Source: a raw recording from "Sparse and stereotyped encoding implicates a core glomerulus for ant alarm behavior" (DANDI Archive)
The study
The authors image odour-evoked calcium signals in the antennal lobe, the brain's first smell centre, of living clonal raider ants (Ooceraea biroi). They ask how alarm pheromones are represented across its glomeruli and how alike this is between individuals.

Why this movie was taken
It is one of many recordings of ants given an alarm pheromone, a general odorant or paraffin oil (negative control); it was not chosen for what it shows. One worker, 92-99 days into adulthood, received 12% 4-methyl-3-heptanol, an alarm pheromone, at 2.3-7.3 s. Olfactory sensory neurons express GCaMP6s (ObirOrco-QF2, 15xQUAS-GCaMP6s), brighter when calcium rises. Right antennal lobe, two-photon; up is lateral, right is anterior, though the picture may be rotated or mirrored. Left panel: fluorescence, fixed contrast, dim planes brightened. Right panel: largest dF/F among the planes against the first two volumes, black 0% or less to white +150%; falls are not shown. Both are maximum projections of 8 of 33 planes, 15 µm apart (35-140 µm deep), so depth is lost. Sideways movement was corrected per plane; remaining movement or depth drift can cause speckle, patches or bright edges. 40 frames, about 1.2 s apart, 0-47.18 s; 0.385 µm per pixel.

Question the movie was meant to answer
Does fluorescence in the antennal lobe change around the odour pulse, and if so where, when and for how long?

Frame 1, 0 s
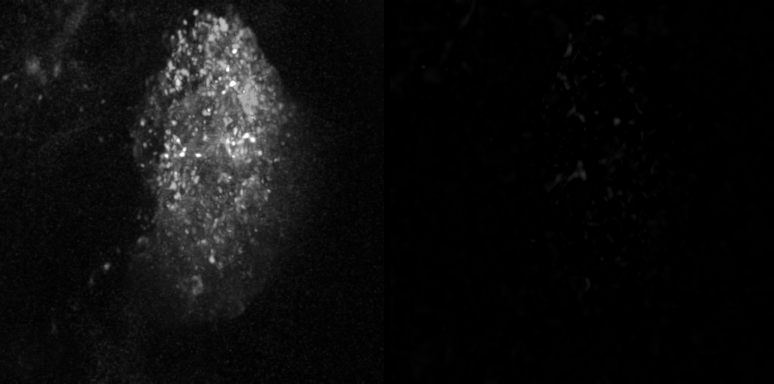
The antennal lobe is resting before the odour arrives, and its sensory axons hold only baseline calcium. Each olfactory sensory neuron has its cell body in the antenna, where odorant receptors pair with Orco to form ligand-gated cation channels. In insects generally, neurons sharing a receptor send their axons to the same glomerulus, a ball of synapses with projection neurons and local interneurons; clonal raider ants have roughly 500. When an odour opens the receptors, spikes travel to the axon terminals, calcium enters through voltage-gated channels, and transmitter is released. GCaMP6s is in the sensory neurons only, so this movie reports the input to the lobe, not its output.

The resting indicator outlines an elongated lobe crowded with sensory arbours. Diffuse neuropil is studded with bright puncta, probably dense terminals or accumulated indicator rather than activity, and the overlapping planes blur individual glomerular borders. The few faint specks in dF/F look like noise or slight movement, and near-zero change is expected because this volume is part of the baseline. In about 2 s, 4-methyl-3-heptanol will test which glomeruli, few or many, carry the alarm signal, and for how long.

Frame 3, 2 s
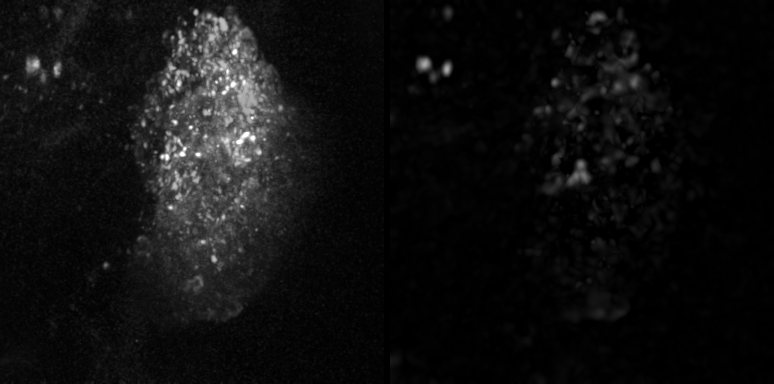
The sensory axons have just reached the start of the odour pulse, but this volume does not yet show a clear alarm response. Weak, patchy dF/F rises appear across much of the lobe, strongest in a small cluster near its middle and in scattered spots toward one end. The near silence before is partly built in, because the first two volumes define the baseline; in other recordings of alarm pheromone too, rises first show at this volume. Some could be the first calcium entering terminals, since the planes are scanned over about a second and GCaMP6s rises within a few hundred milliseconds.

Tissue movement is more likely. Compact bodies outside the lobe brighten just as strongly, resting puncta change pattern and faint strands nearby dim, as if the planes now cut a slightly different depth. The central cluster also flickered before the odour, so it probably sits on a movement-sensitive edge. The ant may have flinched, or the brain simply pulsed. True input should grow into smooth, glomerulus-sized patches that outlast the shift.

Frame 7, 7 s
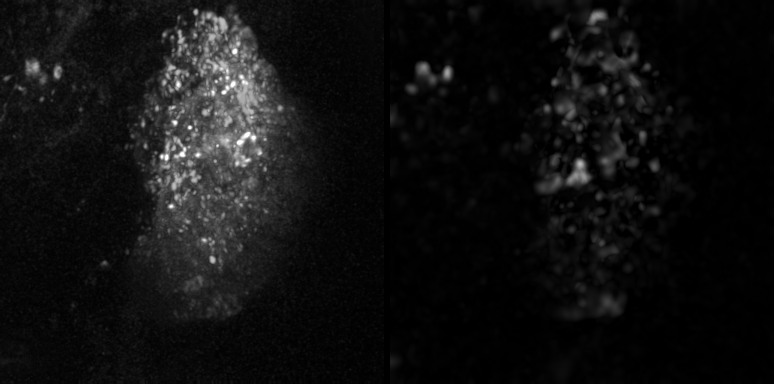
The alarm pheromone has been switched on for nearly the whole 5 s pulse, and the sensory axons show no strong, lasting calcium rise yet, only a possible first sign at the broad end. Little grows through 4 s. At 6 s a faint band lies along the broad end's far edge; at 7 s it roughly doubles, to about 13% dF/F, and fine puncta begin to show just inside the edge. If real, calcium is starting to enter one glomerulus's terminals, late because the vapour must first reach the antenna and the receptors.

The other changes look more like movement. A few smoother patches near the narrow end peak at 6 s and mostly weaken by 7 s, while the central cluster dips at 5 s and is brightest at 7 s. Bodies outside the lobe have stayed raised since 2 s, and more joined them at 5 s as nearby strands came into view. In a repeat of this odour in the same ant, the narrow-end patches and the cluster likewise flash for single volumes long after the pulse, which does not fit odour input.

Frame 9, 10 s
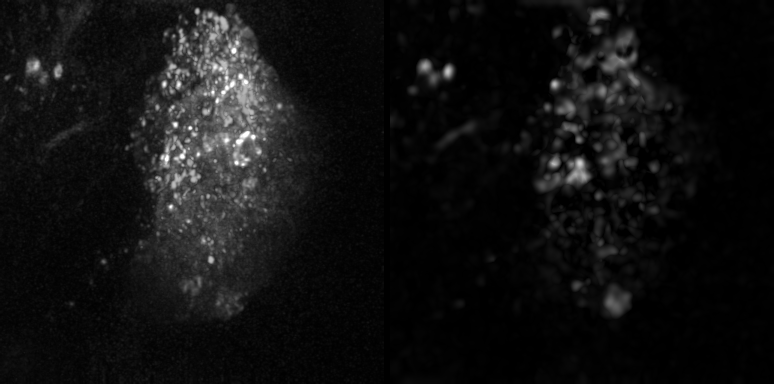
The sensory axons of one glomerulus at the broad end now probably carry the alarm signal, with a rise that becomes clear just after the odour ended at 7.3 s. The weak band along the far edge gives way by 8 s to a smooth, rounded patch, at about twice its earlier dF/F, and the patch holds at 10 s. Raw fluorescence rises there too, as puncta light up throughout its interior, while a ring of terminals right beside it barely changes. Delay in the vapour reaching the antenna probably explains why the rise is so late, and lingering pheromone or continued firing would keep it up.

A depth shift could bring a brighter glomerulus into the planes, but chance movement is an unlikely cause: the patch appears in the same place at the same time when this ant gets the same odour again, and a similar patch appears at about 8 s in two other workers. The central cluster dims at 8 s and rebounds at 10 s, alongside scattered patches and a strand outside the lobe, which still fits movement better than input.

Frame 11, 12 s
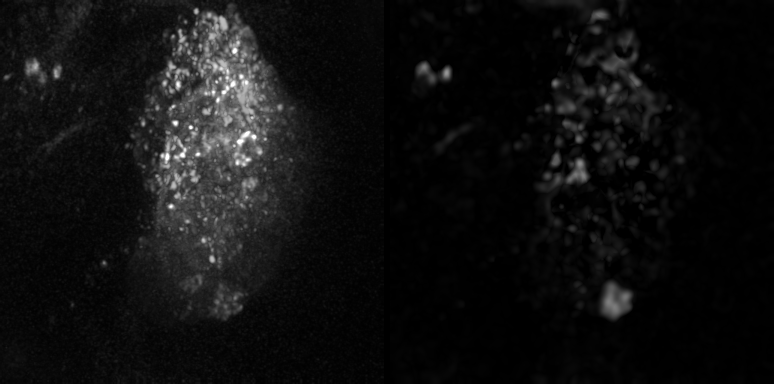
The sensory axons of the broad-end glomerulus keep raised calcium nearly 5 s after the odour ended, while much of the rest of the lobe falls back. The patch stays about level at 11 s, then reaches about 43% dF/F at 12 s, with fluorescence rising and its interior puncta sharpening into a glomerulus about 11 µm across. The central cluster and the patches toward the narrow end peak at 11 s and weaken by 12 s, so the patch is not simply following lobe-wide flicker.

Sustained calcium this long after the pulse outlasts GCaMP6s's own decay, so the neurons are probably still firing, perhaps because pheromone lingers at the antenna. Earlier imaging of this species took the odour peak from volumes well after onset (PMC11265976), so a late peak is not unusual. Part of the jump at 12 s may still come from depth, as the lobe's interior changes pattern and bodies outside dim at 11 s and partly recover. The brief rise elsewhere at 11 s probably reflects movement rather than odour input.

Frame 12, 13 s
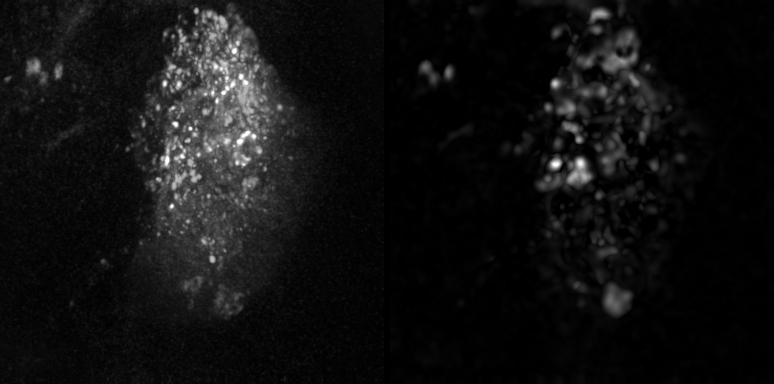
The sensory axons of the broad-end glomerulus still hold calcium above rest nearly 6 s after the pheromone ended, although the patch dims from about 43% to 30% dF/F, in raw fluorescence too. Over the same second the central cluster rebounds sharply, most strongly in two small spots, and scattered patches toward the narrow end strengthen with it. The bodies and strand outside the lobe dim slightly.

The cluster and patch have changed in opposite directions in two successive volumes. A small tilt or depth shift could raise one end while lowering the other, so movement probably rides on top of the patch's calcium and makes it look unsteady. Calcium exchange between glomeruli, such as alternating spontaneous firing or presynaptic inhibition, could also produce opposite changes, but would not readily explain the structures outside the lobe. The cluster's rebound is therefore probably not a new burst of odour input. Some of the patch's dimming might include calcium clearance.

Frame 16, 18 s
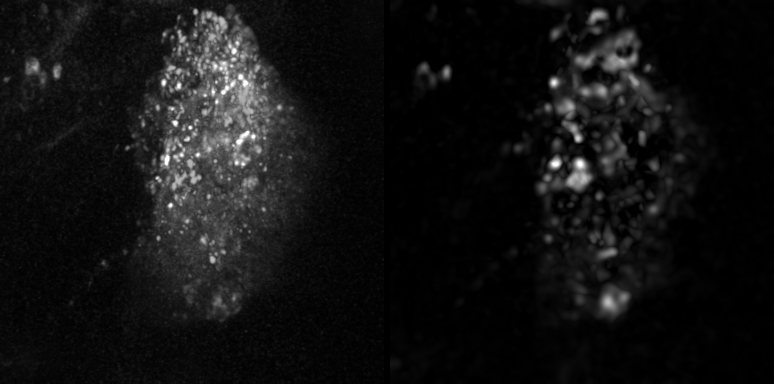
The sensory axons of the broad-end glomerulus remain raised 11 s after the pheromone ended, reaching about 50% dF/F at 16 s, the strongest so far. Continued input to this glomerulus is the best reading, since GCaMP6s usually clears over a second or so once firing stops. The rest of the raised plateau looks more like a lasting shift of the tissue: the central cluster, the patches toward the narrow end and the bodies outside the lobe keep almost the same layout throughout.

Flicker from volume to volume rides on both. The cluster eases at 16 s and brightens again at 17 s, while the broad-end patch brightens at 16 s and dims at 17 s. By 18 s both are bright, so they do not strictly alternate, which weakens the case for mutual inhibition or a simple tilt. The outside strand fades after 16 s, and diffuse neuropil rises around the patch at 18 s, again probably from a changing depth. Sustained firing in the cluster cannot be excluded.

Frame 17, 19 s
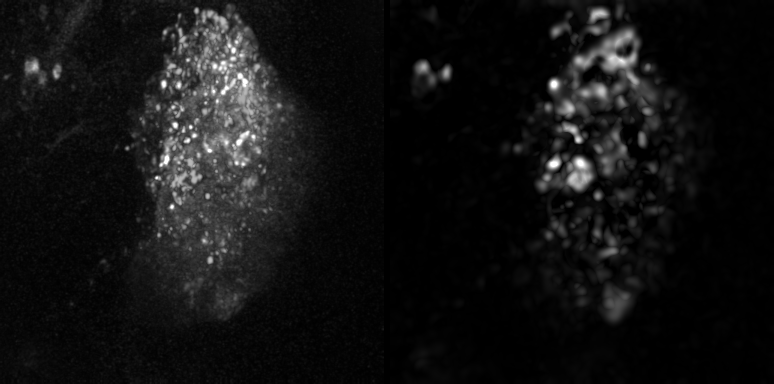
The sensory axons of the broad-end glomerulus still stand above rest nearly 12 s after the pheromone ended, though the patch falls from about 43% to 28% dF/F in one volume. GCaMP6s could fall about this fast if firing stopped, but the patch's puncta also fade into a smoother haze, as expected if the planes have slid off the brightest terminals. The response is thus probably continuing beneath a small movement.

The central cluster stays high and fills out a little, and the arc of patches toward the narrow end strengthens with it. The bodies outside the lobe strengthen too, and one nearby strand changes its visible length. A shared change that includes structures beyond the lobe favours a depth shift or tilt over a new burst of input. The arc's stable, smooth shape still leaves room for sustained calcium in a few glomeruli, though its timing gives no support for an odour response.

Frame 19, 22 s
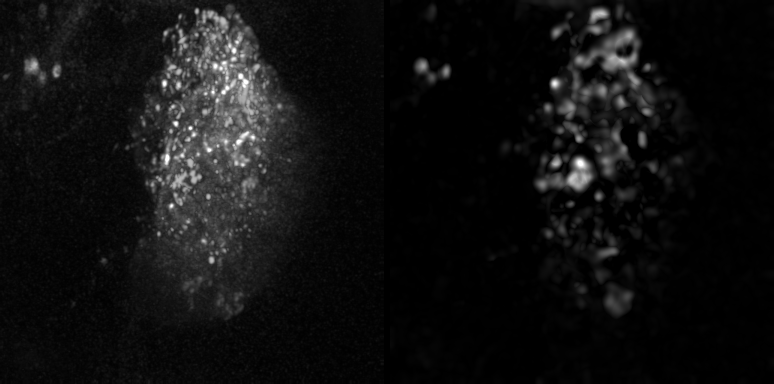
The sensory axons of the broad-end glomerulus hold a smaller calcium rise nearly 15 s after the pheromone ended: about 30% dF/F at 21 s and 19% at 22 s, lower than at 16-18 s. That could be the response beginning to decay, although at 21 s the patch shrinks to a smaller, concentrated bright spot and at 22 s its puncta and rounded outline return, so the planes are also shifting across its terminals.

Elsewhere the raised layout reaches its strongest so far at 21 s, when the central cluster passes 80% dF/F and the narrow-end arc, the bodies outside and a faint band along one side all strengthen together. At 22 s the side band fades, as do the spot beside the cluster and several small patches toward the narrow end, while the cluster's main rounded part and the arc stay raised but weaker. The nearby strand outside has faded away and the bodies dim. A partial depth shift accounts for most of this; sustained firing in the persistent areas remains possible but unproven.

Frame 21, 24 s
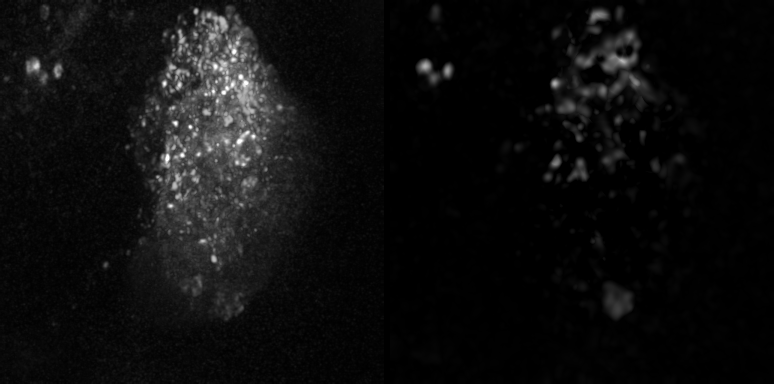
The sensory axons of the broad-end glomerulus stay raised as the plateau elsewhere breaks, about 16 s after the pheromone ended. Most areas, including the central cluster, brighten slightly at 23 s; by 24 s the cluster has collapsed into small fragments, and the fine patches through the middle have nearly gone. GCaMP6s could fall substantially in a second if firing stopped, but the cluster's resting puncta also break into a different arrangement, and its raw fluorescence drops below the pre-odour level. A sudden movement in depth therefore explains the loss better than many terminals clearing calcium together.

This movement is a useful test of the response. The lobe now looks more like its starting view than at any time in the past several seconds, and the ring of terminals beside the broad-end patch regains its original shape, yet the patch itself is still about 18% above baseline. A mere change of plane would have removed it. The bodies outside stay raised, so the return is incomplete. The narrow-end arc dims but survives. The shift I described at 18 s was not permanent for the cluster.

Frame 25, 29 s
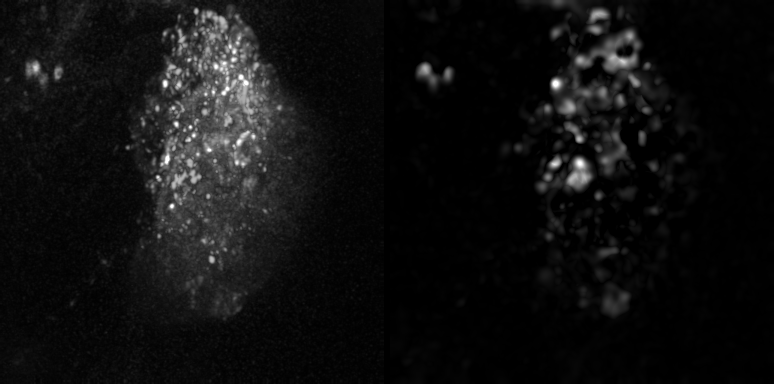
The sensory axons of the broad-end glomerulus are probably in the declining phase of their response, about 18-22 s after the pheromone ended. The patch is only 12% above baseline at 25 s, is brightest at 27 s at about 33%, then falls to 14-17% at 28-29 s. At 25 s the planes lie closest to their starting view and the patch is still raised, so some calcium probably remains; the swings between volumes are mostly depth.

The central cluster regains its high signal without odour timing. Most areas dim slightly at 25 s and recover a little by 27 s. The cluster then jumps in a single volume at 28 s and stays high at 29 s, when the narrow-end arc and several small spots beside it strengthen too. GCaMP6s could rise this fast if one glomerulus's axons fired spontaneously. However, the cluster fills out around the fragments left at 24 s, and its resting puncta regroup, so the same terminals have more likely moved back into the planes. Tissue beyond the narrow end also appears from 25 s and weakens by 29 s, supporting movement or tilt.

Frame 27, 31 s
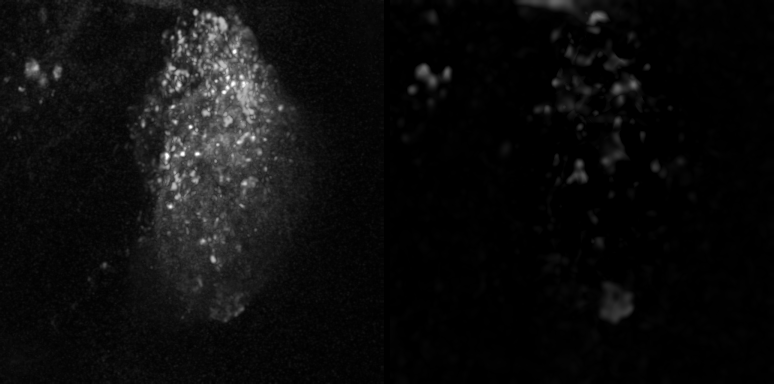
The sensory axons of the broad-end glomerulus keep a weak remainder of their rise 24 s after the pheromone ended. The patch fades to about 8% dF/F at 30 s and returns to about 18% at 31 s with a clear outline, well below its earlier strength. Its return comes as the lobe moves back toward the position it had at 24 s, close to the starting view, so a little calcium has probably persisted and the planes have come back onto it.

The central cluster and narrow-end arc strengthen at 30 s, then collapse together in one volume, leaving a small three-lobed remnant of the cluster much like the fragments seen at 24 s. GCaMP6s could lose much of its signal in a second if firing stopped, but resting puncta also rearrange across the lobe, and tissue beyond the narrow end and the bodies outside brighten as the lobe falls. The patch and cluster again trade places, as one end tilting in while the other tilts out would produce, so movement sets the flicker even where some calcium remains.

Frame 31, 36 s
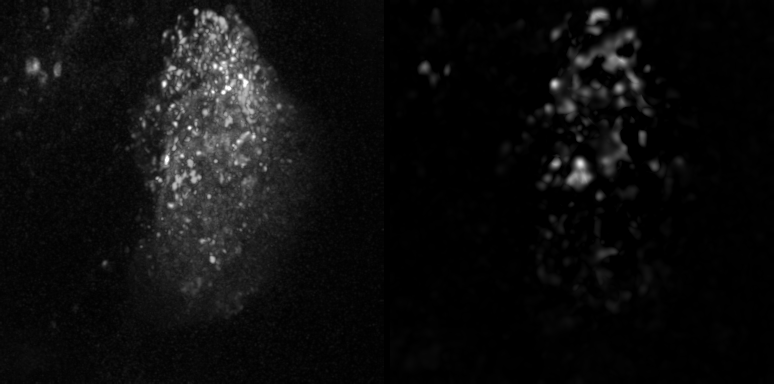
The sensory axons of the broad-end glomerulus come close to rest by 29 s after the pheromone ended. The patch is about 17% above baseline at 33 s, 7% at 34 s, 17% at 35 s and 4% at 36 s, where its outline is lost in fluorescence too. A slow fall of calcium probably underlies this, with depth changes adding the dips and recoveries.

The central cluster and narrow-end arc recover again, most likely as the brain moves back through the planes. The change is staggered. The lobe barely alters until 33 s, apart from small spots strengthening. At 34 s the tissue beyond the narrow end vanishes and the cluster remnant thins. Only then does the cluster refill, at 35 s, around the same three-lobed remnant, brightening further at 36 s with the arc. Because the tissue outside shifts a volume before the cluster rises, movement probably leads and the dF/F follows. Spontaneous firing in the cluster's axons could still add calcium, but would not explain the changes outside the lobe.

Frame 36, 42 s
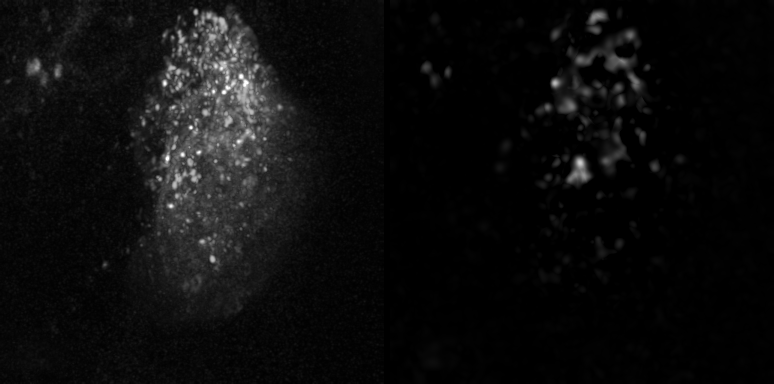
The sensory axons of the broad-end glomerulus have returned to rest 35 s after the pheromone ended: the patch leaves only a weak trace at 39-40 s, below 10% dF/F, and is gone by 42 s. This completes a fall of tens of seconds, much slower than GCaMP6s's own decay, so odour or firing probably lingered and then ran out.

The rest of the raised layout holds, and its strength rises and falls with tissue outside the lobe. The central cluster and narrow-end arc stay in place, dip at 39 s, strengthen through 41 s and fade together at 42 s, while the cluster's main rounded part survives. The bodies outside follow much the same course, and tissue beyond the narrow end appears at 38 s, vanishes at 39 s, returns at 40-41 s and is gone again at 42 s. Calcium in one glomerulus's axons would not be expected to follow all these structures, so small brain movements in depth remain likeliest. That outside tissue rose as the lobe fell at 31 s but now rises with it suggests more than one direction of movement.

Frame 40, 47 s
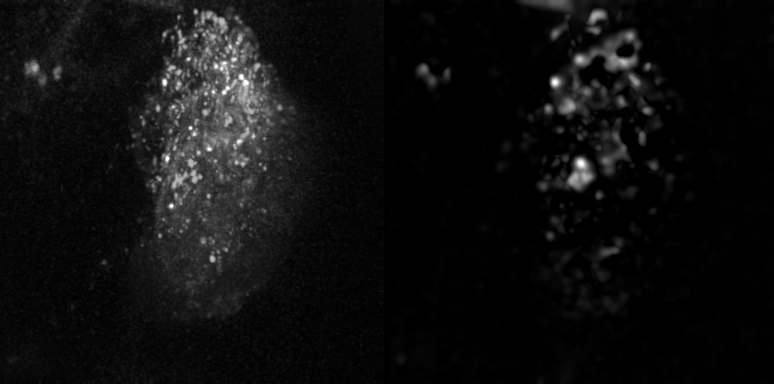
The sensory axons end the recording with the alarm signal over: the broad-end glomerulus stays near rest, at about 5-7% dF/F at 45-47 s, 40 s after the pheromone stopped. Over the whole movie it is the one area that rises around the end of the pulse, stays up for roughly 20-25 s through several movements and then fades. Published imaging in this species found that alarm pheromones activate only a small fraction of about 500 glomeruli (PMC11265976), which fits such a local response. Others could be hidden by movement or lie between the displayed planes.

The central cluster and narrow-end arc follow no such course and are stronger now than during the pulse. They refill in place at 44-45 s, the cluster eases at 46 s and brightens again at 47 s. Tissue beyond the narrow end enters abruptly at 45 s and stays, while faint specks spread through the broad end, so another depth movement is likelier than firing in many glomeruli. Spontaneous calcium in the cluster cannot be excluded.

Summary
Olfactory sensory neurons carry odour signals from the antenna to the glomeruli of the antennal lobe, where spikes admit calcium into their terminals. GCaMP6s reports that input, but not the lobe's output. At 0 s the terminals held baseline calcium. During most of the 4-methyl-3-heptanol pulse (2.3-7.3 s) only weak, scattered rises appeared, alongside changes outside the lobe. One glomerulus at the broad end, about 11 µm across, began to brighten at 7 s, was clear by 8 s, peaked near 50% dF/F at 16 s, was still raised at 24 and 31 s and was near rest from about 36 s. This is probably the alarm response. The central cluster and narrow-end arc behaved differently: they rose mostly after the odour, with a plateau at 13-23 s, collapsed at 24 s and 31 s, recovered at 28-29 s and 35-36 s, and stayed high to 47 s. Resting puncta rearranged with these changes, and tissue outside the lobe often changed too, so depth movement probably dominates them. Spontaneous firing there cannot be excluded.

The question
Probably yes, in one place. Fluorescence rises in a single glomerulus at the lobe's broad end, about 5-6 s after the odour was switched on, stays up for roughly 20-25 s and fades over the following 5-10 s. Movement makes it flicker, but does not readily explain it: the patch outlasts the cluster's collapse at 24 s, when the view returns toward its starting position, and a ring of terminals beside it barely brightens. The same patch appears at about 8 s when this ant receives the odour again, and a similar one in two other workers. It does not appear when this ant receives 4-methyl-3-heptanone, although other glomeruli do. No lobe-wide odour response is seen. The cluster and arc are strongest at 21 s and low at 31 s, without odour timing. Further small responses could be hidden by movement, and a paraffin oil trial was not compared.

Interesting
1. The broad-end glomerulus answers 4-methyl-3-heptanol but not 4-methyl-3-heptanone in this ant. It might be the glomerulus called PGa, which does not respond to the ketone (PMC11265976). Moderate confidence in the difference, low in the identity, because one ketone trial was compared and depth can vary. Repeated trials of both odours and paraffin oil, matched to an anatomical map, would test it.

2. The response starts late and lasts several times longer than the pulse. Slow vapour delivery, pheromone lingering at the antenna, or prolonged firing could each contribute. High confidence in the slow course, low in its cause. Measuring odour at the antenna with a photoionisation detector while recording from sensilla would separate these.

3. Sensory terminals sometimes form rings of bright puncta around a dimmer centre, clearest beside the middle of the lobe at 12 s. Terminals may concentrate at a glomerulus's rim, as in several other insects. Moderate confidence in the ring, low in its meaning, because planes overlap. High-resolution stacks with synaptic and projection-neuron labels would test it.

